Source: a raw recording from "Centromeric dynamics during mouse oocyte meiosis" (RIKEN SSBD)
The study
A collection of confocal time-lapses of live mouse oocytes in meiosis, made to examine SUMO, PIAS ligases, Sgo2 and PP2A at centromeres, and centromeric cohesion.

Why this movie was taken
It is one of several recordings of oocytes expressing mNeonGreen-CENP-C, some Sgo2-/- and some Sgo2+/+; this oocyte is Sgo2-/-. No drug or other stimulus is mentioned. Left panel: fluorescence, a maximum projection of 21 planes 1.2 µm apart; green is mNeonGreen-CENP-C (targets kinetochores), magenta is H2B-mCherry (chromosomes). Right panel: transmitted light, middle plane only. Each panel is about 30 µm wide, 0.068 µm per pixel in the record. 360 frames, about 1.81 min apart, 0 to 648.9 min; time zero is the start of the recording and its meiotic stage is not recorded. Seven frames are missing and black. Whole-field jumps are probably microscope re-centring. Images are smoothed, gamma 0.8, with fixed contrast per channel; bleaching is uncorrected, so dimming may not be biological. Projection hides depth, so overlapping spots may not be close together.
Question the movie was meant to answer (inferred from the record): how do kinetochores and chromosomes behave over time during meiosis in an oocyte lacking Sgo2?

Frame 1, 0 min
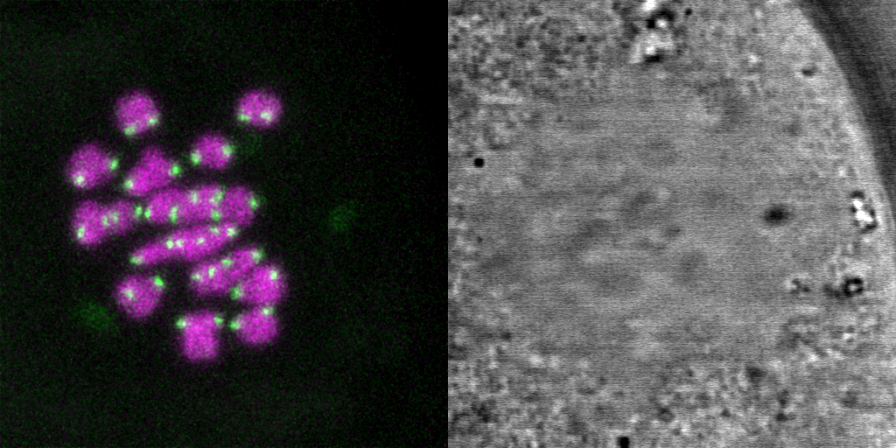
This Sgo2-/- oocyte appears to be in meiosis I, probably late prometaphase or metaphase, with its bivalents largely bioriented. A mouse oocyte has 20 bivalents, each a pair of recombined homologues held together by crossovers and arm cohesion. Sister kinetochores normally act as one unit, so spindle microtubules pull whole homologues toward opposite poles. At anaphase I, separase cleaves the cohesin subunit Rec8 along the arms. In other work, Sgo2 recruits PP2A to keep centromeric Rec8 dephosphorylated and uncleaved, so sisters stay joined until meiosis II. Without Sgo2, sisters are expected to lose their centromeric link at anaphase I; the movie can test when and how this happens.

For now cohesion seems to hold. H2B marks compact, condensed chromosomes, and most isolated bivalents carry two mNeonGreen-CENP-C foci on opposite sides, each presumably a sister pair too close to resolve. These pairs lie roughly along a common axis pointing toward the nearby cortex, which suggests opposed pulling by a spindle. The bivalents form a loose band across that axis, though overlap in projection prevents a count of 20. In transmitted light, organelles are excluded from a broad smooth zone, probably the spindle, reaching close to the cortex. No polar body is visible in this field.

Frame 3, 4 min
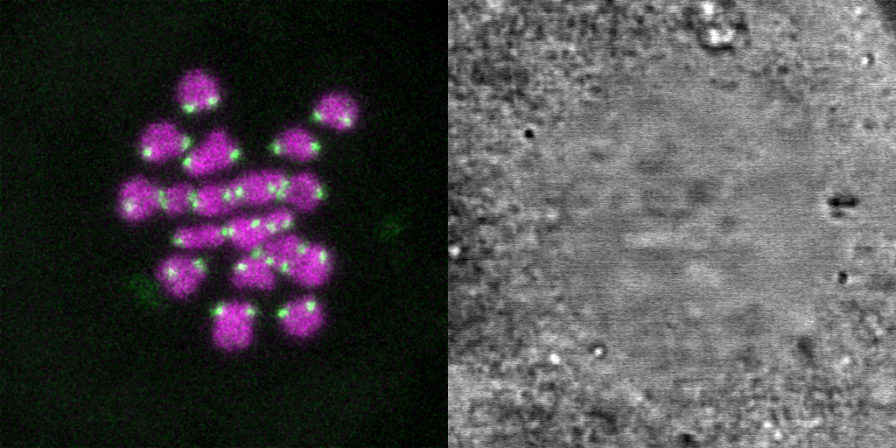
The oocyte remains in meiosis I with its bivalents bioriented. Isolated bivalents keep two opposed mNeonGreen-CENP-C foci and no homologues part, so crossovers plus arm cohesion still appear to resist spindle pull, and separase has probably not been activated. Loss of Sgo2 has produced no visible loss of cohesion so far.

The bivalents still adjust along the spindle axis. In the central rows, overlapping ones slide relative to each other into a more stretched, end-to-end string, so they are not yet settled on a tight plate. Outer bivalents hold their CENP-C foci toward the spindle interior while their arms point outward, as expected if kinetochores grip microtubules and the arms are left at the periphery of this telocentric karyotype.

The kinetochore axis also turns by roughly 10°. Two faint, diffuse patches flanking the chromosomes turn with it; they may mark spindle pole regions. Whether the spindle turned or the whole oocyte rolled is unclear, as the field also shifted.

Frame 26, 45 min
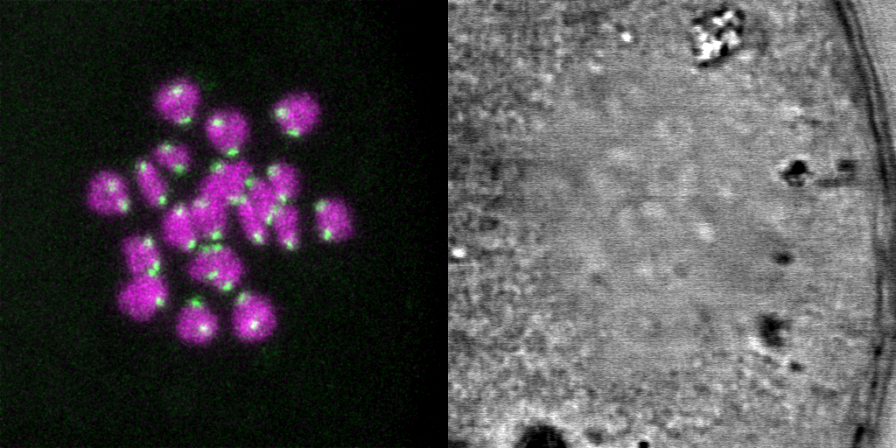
The oocyte stays in meiosis I, and its main change is a three-dimensional reorientation of the spindle axis. The paired mNeonGreen-CENP-C foci first swing together, then by 25 min crowd close in projection while the bivalents fan into a rosette, as expected if the metaphase plate is viewed nearly along the spindle axis. The foci then spread again along a new, steeper axis, now running more alongside the cortex than toward it. The shortened spacing is therefore probably foreshortening, not lost tension.

The faint patches turn with this axis and come closer to the chromosomes as it tilts, strengthening their reading as spindle poles. Nearby organelle clusters shift less, favouring a spindle turning within the cytoplasm, perhaps through actin-dependent forces, though oocyte rolling is not excluded.

The rosette resolves roughly 20 chromosome bodies, most with two foci, consistent with intact bivalents. Cohesion still appears to hold without Sgo2, with no anaphase yet.

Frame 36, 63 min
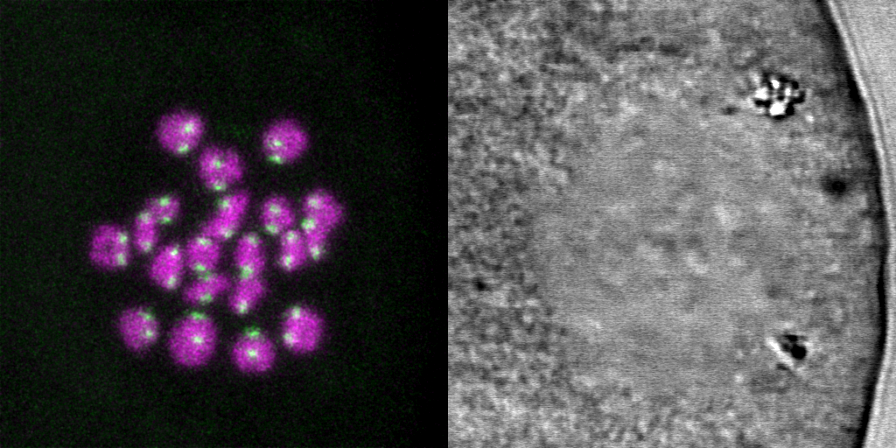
The oocyte remains in metaphase-like meiosis I, with homologues still paired. As the central overlap opens, about 20 separate H2B bodies can be distinguished, most with two mNeonGreen-CENP-C foci. That is the count expected for 20 intact bivalents, and the strongest evidence so far that cohesion survives without Sgo2 at this stage. Sgo2's main protective role is expected only once separase becomes active.

The spindle axis keeps turning. The paired foci swing by roughly 20–30°, mostly after 54 min, and several pairs look closer together. Outer bivalents still hold their foci toward the centre, and one faint putative pole patch now lies nearly among the upper bivalents, so the plate is probably tilting further toward an end-on view, without lost tension.

Tilt may not explain everything: two stacked outer bivalents come to lie side by side, so the plate may also be twisting or bivalents shifting within it. The organelle-poor zone remains separated from the cortex by granular cytoplasm.

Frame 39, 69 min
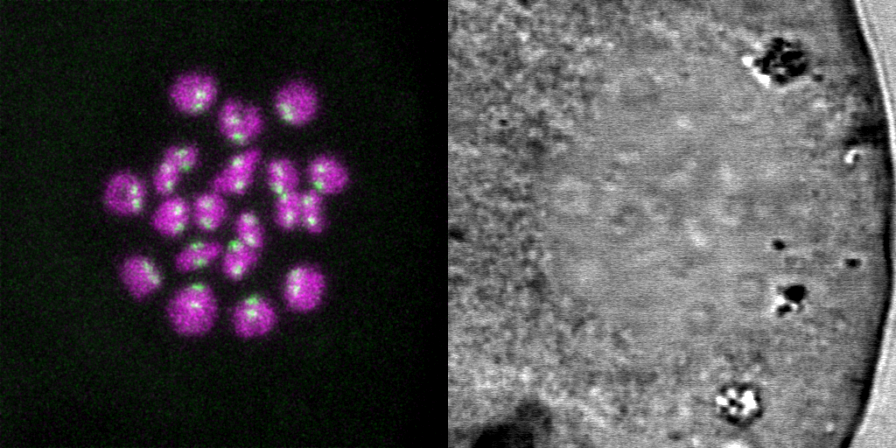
The oocyte holds its metaphase-like meiosis I arrangement while the spindle axis tips further toward the line of sight. The paired mNeonGreen-CENP-C foci keep roughly the same direction but draw closer together in many bivalents, clearly in several outer ones, while the bivalents themselves separate into an open rosette. This suits a plate turning toward an end-on view better than failing tension, which should not also open gaps between bivalents.

The clearer view resolves 20 H2B bodies, most with two foci, so the bivalents appear intact and cohesion still holds without Sgo2. The outer bivalents look broader and keep their foci toward the rosette centre, with arms outward; the inner ones look smaller. Probably longer chromosomes sit at the rim, though orientation also affects apparent size.

Neighbours still shift slightly: the two right-hand bivalents now stay side by side, and a central end-to-end pair overlaps differently. Tilt, minor sliding, or both could explain this. The organelle-poor zone shows no clear approach to the cortex.

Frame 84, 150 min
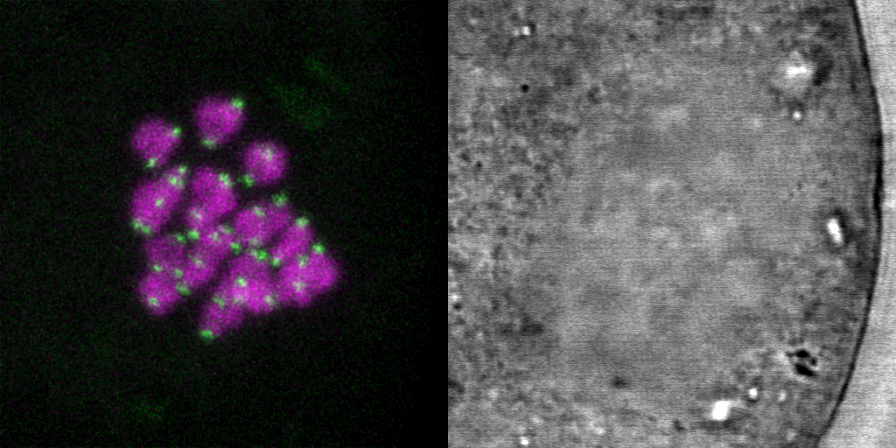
The spindle axis turns back toward the image plane while the oocyte remains in meiosis I. The rosette is still nearly end-on at 83 min. From about 96 min the paired mNeonGreen-CENP-C foci spread again, and by 123 min many sit at opposite ends of their bivalents. In clear outer bivalents the spacing reaches roughly 3–4 µm. This recovery strongly supports foreshortening, not lost tension, as the cause of the earlier close spacing.

The two faint putative pole patches reappear by 123 min on either side of the plate. They end about 24 µm apart, a plausible meiosis I spindle length, along an axis oblique to the cortex. The chromosomes crowd in projection because the plate is now seen more from its edge.

Homologues have not parted, so arm cohesion holds and separase is probably still inhibited. Some foci look like close doublets, perhaps sister kinetochores beginning to resolve, though overlap could explain them. The plate remains broad, and the spindle shows no clear migration to the cortex.

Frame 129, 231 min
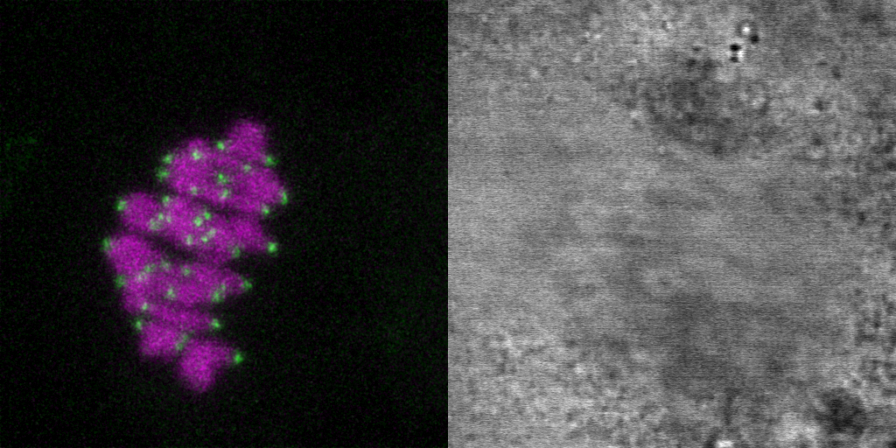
The spindle's continued rotation now shows the plate from its side, and the oocyte is still in metaphase-like meiosis I. The kinetochore axis swings from oblique toward the image plane, and a putative pole patch turns with it. By 217 min many mNeonGreen-CENP-C foci line both faces of a compact chromosome band, about 6–7 µm apart. This is the clearest evidence yet for biorientation: the two sets of kinetochores face opposite poles, while crossovers and arm cohesion hold the homologues under tension. The wider spacing than before probably reflects less foreshortening, though further stretching is possible.

By 231 min the band broadens and foci again overlie its interior, so the plate has probably tilted again or bivalents have shifted within it. No group of homologues moves poleward, arguing against anaphase and active separase. Close doublets among the foci remain ambiguous.

The nearby cortex leaves view after 177 min and organelles rearrange, so the spindle may have moved inward or the oocyte rolled; there is no evidence of approach to that cortex.

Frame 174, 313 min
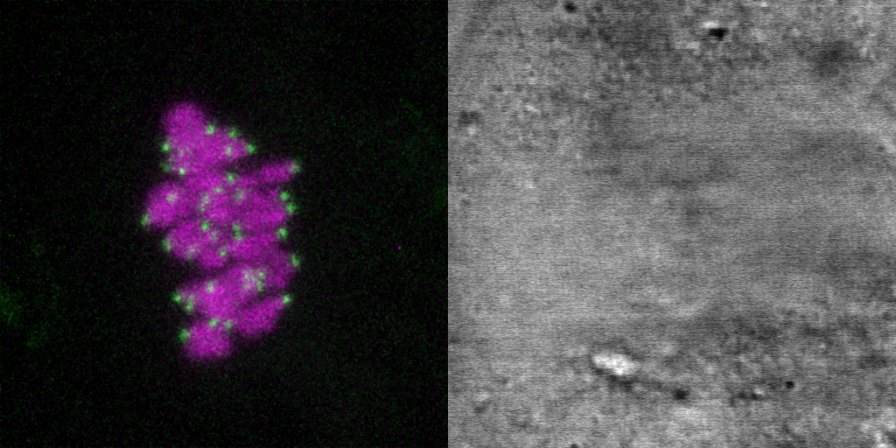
The oocyte remains in metaphase-like meiosis I, its homologues still held together and pulled toward opposite poles. The plate stays mostly side-on, with mNeonGreen-CENP-C foci along both faces, roughly 6–7.5 µm apart. Neither set moves steadily poleward, so there is no sign of separase activation. That width is no greater than in side-on plates of Sgo2+/+ oocytes of the same dataset, so the extra bivalent stretching reported without Sgo2 (PMC3816256) is not evident here.

The spindle turns within the image plane. Between about 258 and 300 min, the bivalents' long axes and the line joining the faint putative poles swing together by roughly 35–40°. The organelle-poor zone does not turn as much, favouring spindle rotation over oocyte rolling. No cortex is in view to judge migration.

Individual bivalents still shift along the axis. Some stand out from the plate at 246 and 271 min, with neighbours staggered toward opposite poles, then the arrangement changes again. This probably reflects fluctuating microtubule pull, partly mixed with tilt. Some foci form close doublets, but only about 40 clear foci are found, the number expected if each of the 40 homologues carries one fused sister pair. Most sister kinetochores therefore still appear unresolved, and many doublets are probably neighbours overlapping in projection.

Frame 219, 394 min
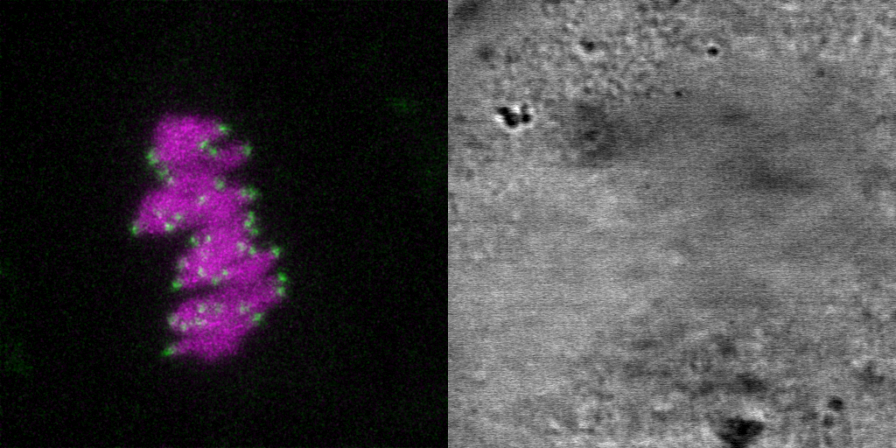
The oocyte stays in metaphase-like meiosis I, with its homologues still joined across a side-on plate. At 325 and 340 min the bivalents form two rows with a gap between them, and mNeonGreen-CENP-C foci face the gap. This is not homologue separation: the clearer bivalents in both rows keep foci at opposite ends, and by 354 min the gap has closed. A tilted, ring-like plate, with near and far sides offset in projection, explains it best.

From 354 min the plate looks narrower, with foci along both faces. Single bivalents still jut toward either pole by about 1–3 µm without taking the whole set along, probably through uneven microtubule pull. The putative poles lie about 30 µm apart; their wider spacing than at 150 min may reflect less tilt, spindle elongation, or both.

A faint curved edge near one pole at 325 min, perhaps cortex, hints at migration but does not establish it. The set still shows only about 40 clear CENP-C foci, close to one per homologue, so most sister kinetochores appear to remain together without Sgo2.

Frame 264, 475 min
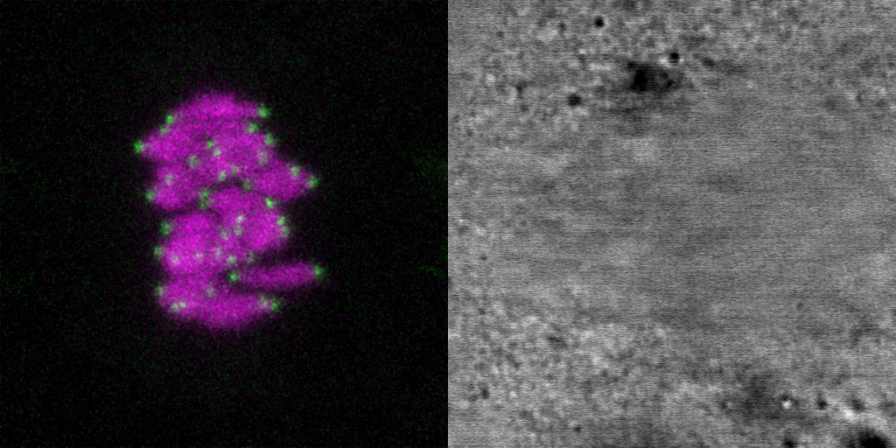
The oocyte remains in metaphase-like meiosis I, with bivalents still individually mobile although most stay bioriented. The clearest is a slender bivalent that stands 2–3 µm beyond its plate neighbours at 475 min, having emerged since 463 min. Its mNeonGreen-CENP-C foci sit at opposite ends, about 5.5–6 µm apart, with continuous H2B between them. It is therefore probably an intact bivalent displaced by uneven microtubule pull, not a homologue released by separase. Another has jutted toward the same pole since about 421 min, so such offsets can persist. Sgo2+/+ oocytes of the same dataset also show single bivalents jutting from the plate, so this mobility need not reflect loss of Sgo2. No set of kinetochores moves poleward together, and clear foci still number little more than 40, so centromeric cohesion shows no visible failure.

The spindle also turns by roughly 20–30°, with bivalent axes and a putative pole patch moving together. This time the organelle-poor zone appears to turn too, so oocyte rolling may contribute, or organelles may be rearranging around the spindle. Migration to the cortex remains unresolved.

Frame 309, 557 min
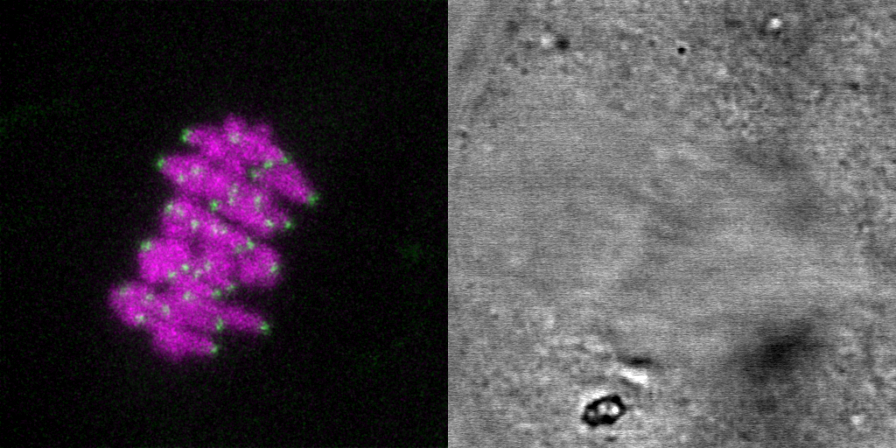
The oocyte still holds meiosis I: the plate keeps adjusting, but homologues do not part after more than nine hours. In other work, Sgo2 helps silence the spindle checkpoint and supports bivalent congression, and its loss delays APC/C activation by about 2 h or blocks it (PMC3816256), so its absence could contribute to the long wait and the uneven plate. This remains a guess: start stages are unknown, and within the dataset one Sgo2+/+ oocyte enters anaphase at about 240 min of recording while two others stay in meiosis I throughout their 437 min.

The slender bivalent draws back toward its neighbours by about 502 min and does not escape poleward, supporting fluctuating microtubule pull on an intact bivalent. Gaps open between rows of bivalents by 542 min, yet mNeonGreen-CENP-C foci still mark opposite ends of the clearer rows, and clear foci stay near 40, as expected if sister kinetochores remain mostly fused.

The spindle turns again, mainly after 517 min: bivalent axes swing by roughly 30°, ending nearly parallel to the line joining the faint putative poles. A curved edge, probably cortex, lies near one pole at 502 and 557 min, strengthening the case for an off-centre spindle, though migration itself was not followed.

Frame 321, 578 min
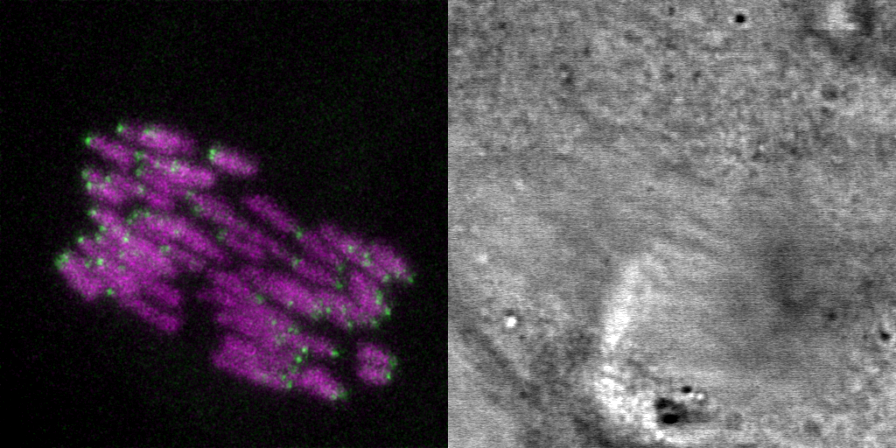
The oocyte has entered anaphase I: its homologues part abruptly and its sister kinetochores come apart at the same moment, so the long wait was not a permanent arrest. The plate is still intact at 568 min, with about 40–45 clear mNeonGreen-CENP-C foci. By 571 min the bivalents stretch and foci line up along the outer faces. The leading foci of the two sets then spread from about 12–13 to 19 µm by 575 min and about 23–24 µm by 578 min, while H2B-marked arms trail inward. This near-synchronous release suggests that APC/C activity freed separase to cleave arm Rec8, letting microtubules pull homologues poleward. Several slender chromosomes still occupy the interzone, with foci at the end facing a pole; they may be late-resolving arms or weakly pulled chromosomes.

Clear foci rise to more than 60 by 571 min and nearly 80 by 575 min, close to the 80 expected if every sister kinetochore is resolved. Resolution alone is not cohesion loss, because foci also split into doublets at anaphase I in a Sgo2+/+ oocyte. There, however, neighbouring foci stay about 0.5–0.7 µm apart on shared dyads, whereas here the typical spacing grows from about 0.6 µm at 571 min to about 1 µm by 575–577 min and many narrow bodies carry one focus. A second Sgo2-/- oocyte does the same. This is good evidence that many sister centromeres lose cohesion as separase acts, as expected without Sgo2, although individual pairs cannot be followed through the overlap.

One set heads toward the nearby cortex, favouring an off-centre spindle; no polar body is yet evident.

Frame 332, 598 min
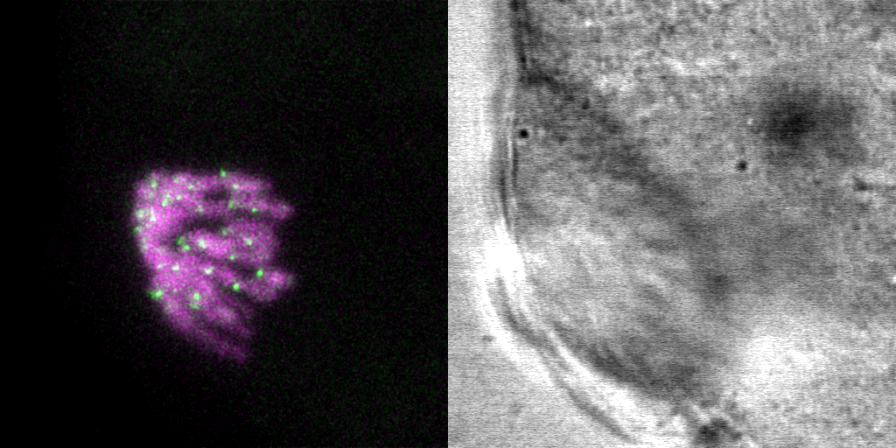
The oocyte completes homologue separation and begins to push one set out as the first polar body. The slender chromosomes left in the interzone join one set or the other, leaving a clear gap by 586 min, so they were slow rather than bridged or stranded. The leading faces continue apart more slowly, from about 24 to 30 µm by 589 min, suggesting anaphase B-like spindle elongation. The cortex beside the outer set then bulges and indents at its edge, probably an actomyosin furrow, though polar body closure is not shown.

The retained set leaves the tracked field. The outer set crowds into a curved mass by 598 min but stays condensed, through clustering at the pole, tilt, or both.

Two slender parallel rods with separate mNeonGreen-CENP-C foci, about 2 µm apart, stay side by side through much of segregation. If sisters, their centromeric cohesion is gone, as expected without Sgo2; they could instead be chromatids of different chromosomes.

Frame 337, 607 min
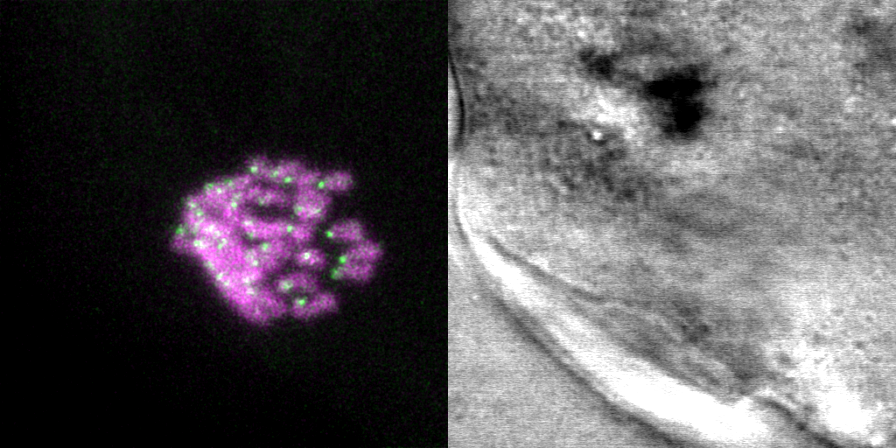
The outer chromosome set stays condensed beneath the cortex while its chromosomes fan apart, so the oocyte is still in late anaphase or telophase I, with no sign of nuclear re-formation. Mostly after 602 min, the curved mass opens into a rosette of short H2B bodies, many with one mNeonGreen-CENP-C focus at the end facing the crowded side. Neighbouring arms separate and look shorter, as expected if the set tips toward a pole-on view; loosening as spindle forces fall could add to it. A small group on the inner side stands slightly apart but is not lost.

The rosette shows many single foci, fitting sister separation without Sgo2, but one pair in the inner group stays about 1 µm apart, so complete loss of sister association is unproven. The set keeps roughly the same distance from the cortex as the cortical outline shifts, suggesting some rolling. The bright rim outside the membrane widens, probably perivitelline space opening as the cortex reshapes, but polar body closure is not visible.

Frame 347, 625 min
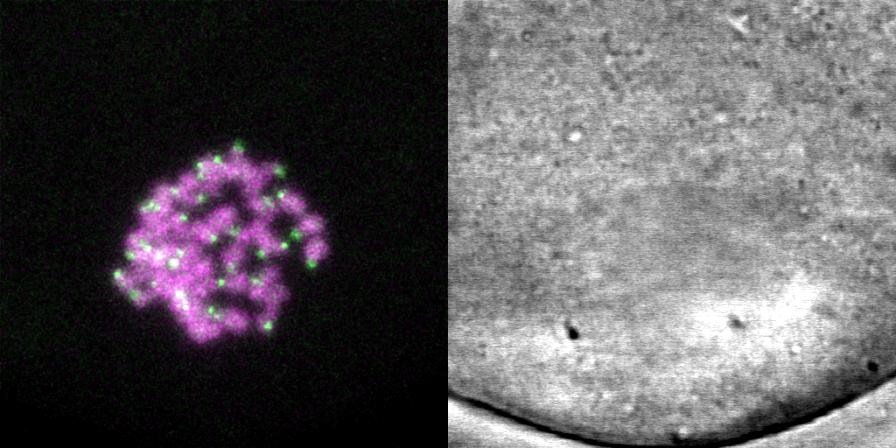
The outer chromosome set stays condensed as its kinetochores lose their shared poleward alignment, suggesting a passage from telophase I toward a prometaphase II-like state without nuclear re-formation. The set rounds up to about 14 µm across, mostly between 613 and 620 min, and mNeonGreen-CENP-C foci come to face various directions, many outward. Probably the anaphase spindle is losing its grip and chromosomes are being recaptured individually, though a turn toward pole-on view contributes. The inner group rejoins the rim by about 620 min.

Two neighbouring rods at the lower rim part at their kinetochore ends: their foci separate from about 1.5 to 3.5 µm while their H2B bodies seem to touch at the far ends, forming an arc. If sisters, they have lost centromeric cohesion, as expected without Sgo2; two unrelated chromatids touching could look the same.

The cortical indentation flattens and is not visible by 622 min. The furrow may have regressed, but the transmitted-light plane or the oocyte's position also changed, so failed polar body formation is not established.

